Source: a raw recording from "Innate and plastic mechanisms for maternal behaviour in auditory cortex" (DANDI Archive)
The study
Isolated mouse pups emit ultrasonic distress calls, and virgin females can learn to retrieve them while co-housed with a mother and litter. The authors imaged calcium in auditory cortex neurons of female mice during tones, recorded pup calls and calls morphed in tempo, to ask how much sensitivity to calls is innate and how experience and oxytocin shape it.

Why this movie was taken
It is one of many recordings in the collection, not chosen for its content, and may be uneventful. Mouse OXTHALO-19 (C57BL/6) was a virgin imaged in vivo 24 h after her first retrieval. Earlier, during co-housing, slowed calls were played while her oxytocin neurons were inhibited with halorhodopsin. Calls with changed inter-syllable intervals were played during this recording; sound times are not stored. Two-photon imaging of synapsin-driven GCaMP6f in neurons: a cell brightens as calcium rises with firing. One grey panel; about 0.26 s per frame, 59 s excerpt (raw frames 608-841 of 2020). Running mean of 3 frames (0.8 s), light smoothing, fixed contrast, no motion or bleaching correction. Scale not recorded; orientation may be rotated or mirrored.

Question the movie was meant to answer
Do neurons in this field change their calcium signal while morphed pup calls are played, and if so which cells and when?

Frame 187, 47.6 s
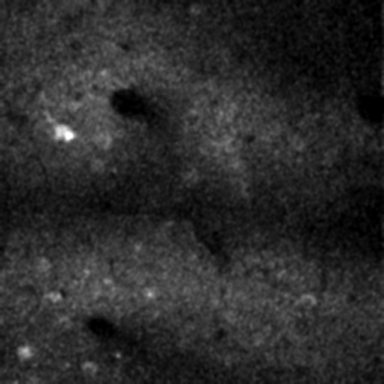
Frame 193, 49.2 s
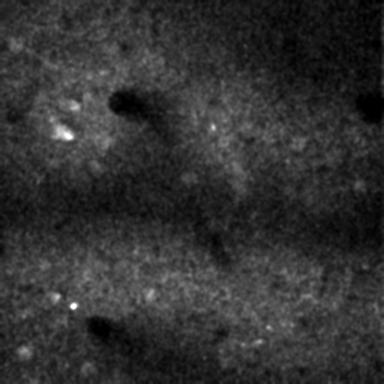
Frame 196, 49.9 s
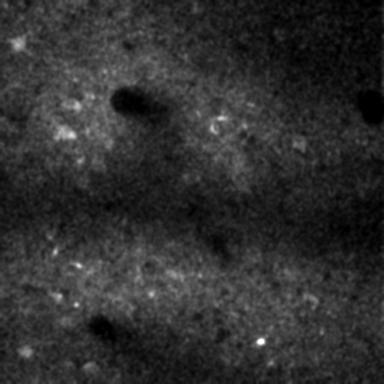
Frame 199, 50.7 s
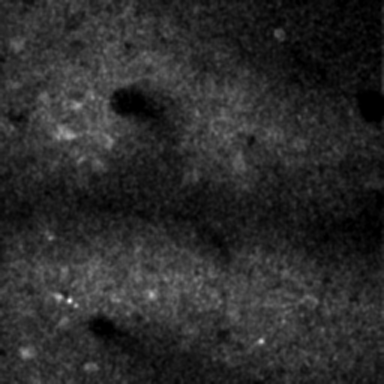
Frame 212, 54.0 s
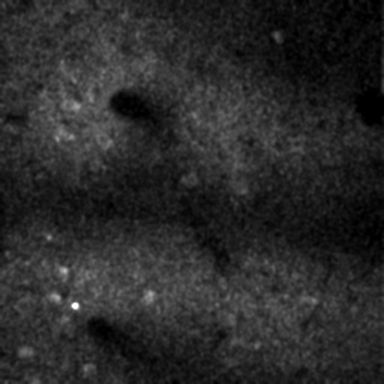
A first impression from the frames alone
A single field-wide neuropil rise recruits scattered somata and neurites but not the two most active somata. Seen: neuropil was steady to within a few percent for about 48 s, then rose nearly 20% everywhere around 49.4 s and fell within about 2 s. A corner soma with a thin process, curved soma rims right of the large gap and several short neurites brightened with it. The repeatedly firing neuron was dimming and the filled soma stayed dim, so the event drew on a different set of elements from the earlier bursts. The tissue slid sideways in the same second but stayed displaced while neuropil fell, which favours calcium over the slide alone. Established: movement and arousal modulate auditory cortex, and sounds can evoke body twitches. Inference: a brief shared volley from arousal, movement, a call or several of these, which spared or suppressed the two usual active cells.

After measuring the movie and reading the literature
Brief field-wide brightening around a brain movement
In one recording a patch of hearing cortex and ten scattered spots brightened together for about two seconds around a movement of the brain, most likely through a rise in calcium, and although its two busiest cells did not join in, they stayed out of most such brightenings in this patch, so there is no sign of a special set of cells.

What could not be settled comes first. There are no sound times, no body video and no depth stack. Across six movies only 7 of 20 motion onsets were followed by a neuropil rise above 5%, against 4.1 by chance (p=0.089). A vessel-area depth proxy was inconclusive because it largely missed a plane change plainly visible in a sister movie. Cause and mechanism are therefore inference.

The event itself is real. Near 49 s the field median rises 18% and is near baseline by frame 200. Ten compact objects brighten with it, and 9 of 10 fade by frames 200-205. A corner soma more than doubles; curved rims, a far-right soma and short neurites join. Both usual active cells fail to rise. The count of bright objects does not fully recover, with 3 to 5 remaining and up to 7 later.

Calcium is the best reading, at about 70%. Between frames 196 and 202 the tissue holds almost the same displaced position while neuropil falls to baseline, so the sideways slide alone cannot explain it. The filled soma stays flat and gain is uneven, so a light or gain change does not fit. A transient depth shift could still contribute, and remains about 25% likely as the main cause. The three-frame average cannot create a rise of about eight frames; unregistered single-plane imaging could create part of it.

Movement is a plausible trigger, at about 50%. The first jolt precedes the climb by 1.5 to 2 s. Image speed leads neuropil in 4 of 6 movies, but not significantly in the other two, including this one. In 212 the coupling is strongest at zero lag, and in 239 neuropil first dips; both could reflect focus.

The special-ensemble claim is not supported. In the three movies of this field neither active cell rose by half at 11 of 17 neuropil peaks, so their absence is ordinary. The repeating soma had just peaked and decayed with a 1.6 s time constant, against 1.9 to 2.7 s elsewhere: the fastest of four, but weak evidence for suppression. In 236 that soma reached its maximum in a movement bout; the filled soma was bright too, though no brighter than its usual peaks beyond about 7%, and the surround also rose.

The nearest opened work, PMC13326863, shows a small subset of auditory cortex cells changing around brief twitches. What is left here is one more example, with neuropil, from 234 of 2020 raw frames. The source paper could not be opened.

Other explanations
1. Axial shift as main cause, about 25%; partial contributor likely. For: objects persist at 200-217; displaced frames in 236 visibly change plane; zero-lag coupling in 212. Against: neuropil and 9 of 10 objects fade while the slide persists. Not excluded, since depth may relax independently of lateral shift.
2. Pup call alone, about 25%, or a call with a sound-triggered twitch. No sound times; a guessed 40-frame trial period had no support in the traces, which does not test the true stimulus.
3. Stray light or uniform gain change, under 5%. Against: flat filled soma, uneven gain, small absolute change in vessel cores.
4. Active sparing or suppression of the two cells, about 5%. Against: neither rose at 11 of 17 neuropil peaks; decay of the repeating soma 1.64 s against 1.94, 2.09 and 2.71 s. It is the fastest of the four, so slight suppression is not strictly excluded.

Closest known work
Nearest: PMC13326863 (opened). Two-photon imaging of mouse auditory cortex during whisking with whole-body twitches; 399 of 6,359 neurons modulated by spontaneous whisking, many responding differently when sound triggers it. Same: a sparse subset changing around a brief movement, if the present trigger is movement. Differs: filmed behaviour, known sound times, many trials, somata and not neuropil. Left as new: only this one untriggered example in the OXTHALO maternal preparation, with neuropil included.
PMC10499203 (passages): activity of 335 of 647 auditory cortex neurons correlates positively with running speed.
PMC7318612 (passages): axial motion gives false calcium-like signals in visual cortex; image similarity is a weak depth measure in dense label.
PMC8387235 (passages): related maternal paradigm; no such event in the passages read.
PMC9905016 (search abstract only): sound-evoked visual cortex activity predicted by small body movements.

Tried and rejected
Rejected: stray light or uniform gain; in-plane slide alone. Corrected: first vessel ROIs misplaced (replaced). Inconclusive: template correlation for depth, biased by closeness in time; vessel-area depth proxy, which mostly failed its positive control. Negative: 40-frame stimulus period; speed-neuropil lag in the main movie and 221; motion onset followed by neuropil rise, 7 of 20, p=0.089.
Processing: the 3-frame running mean can smear the event by one frame (0.26 s) each side and lower its peak, but cannot create a rise that spans about 8 frames. Single-plane imaging without motion correction can create false brightening through depth. The excerpt covers 234 of 2020 raw frames, so frequency in the recording is unknown. Display clipping limits the vessel reference.

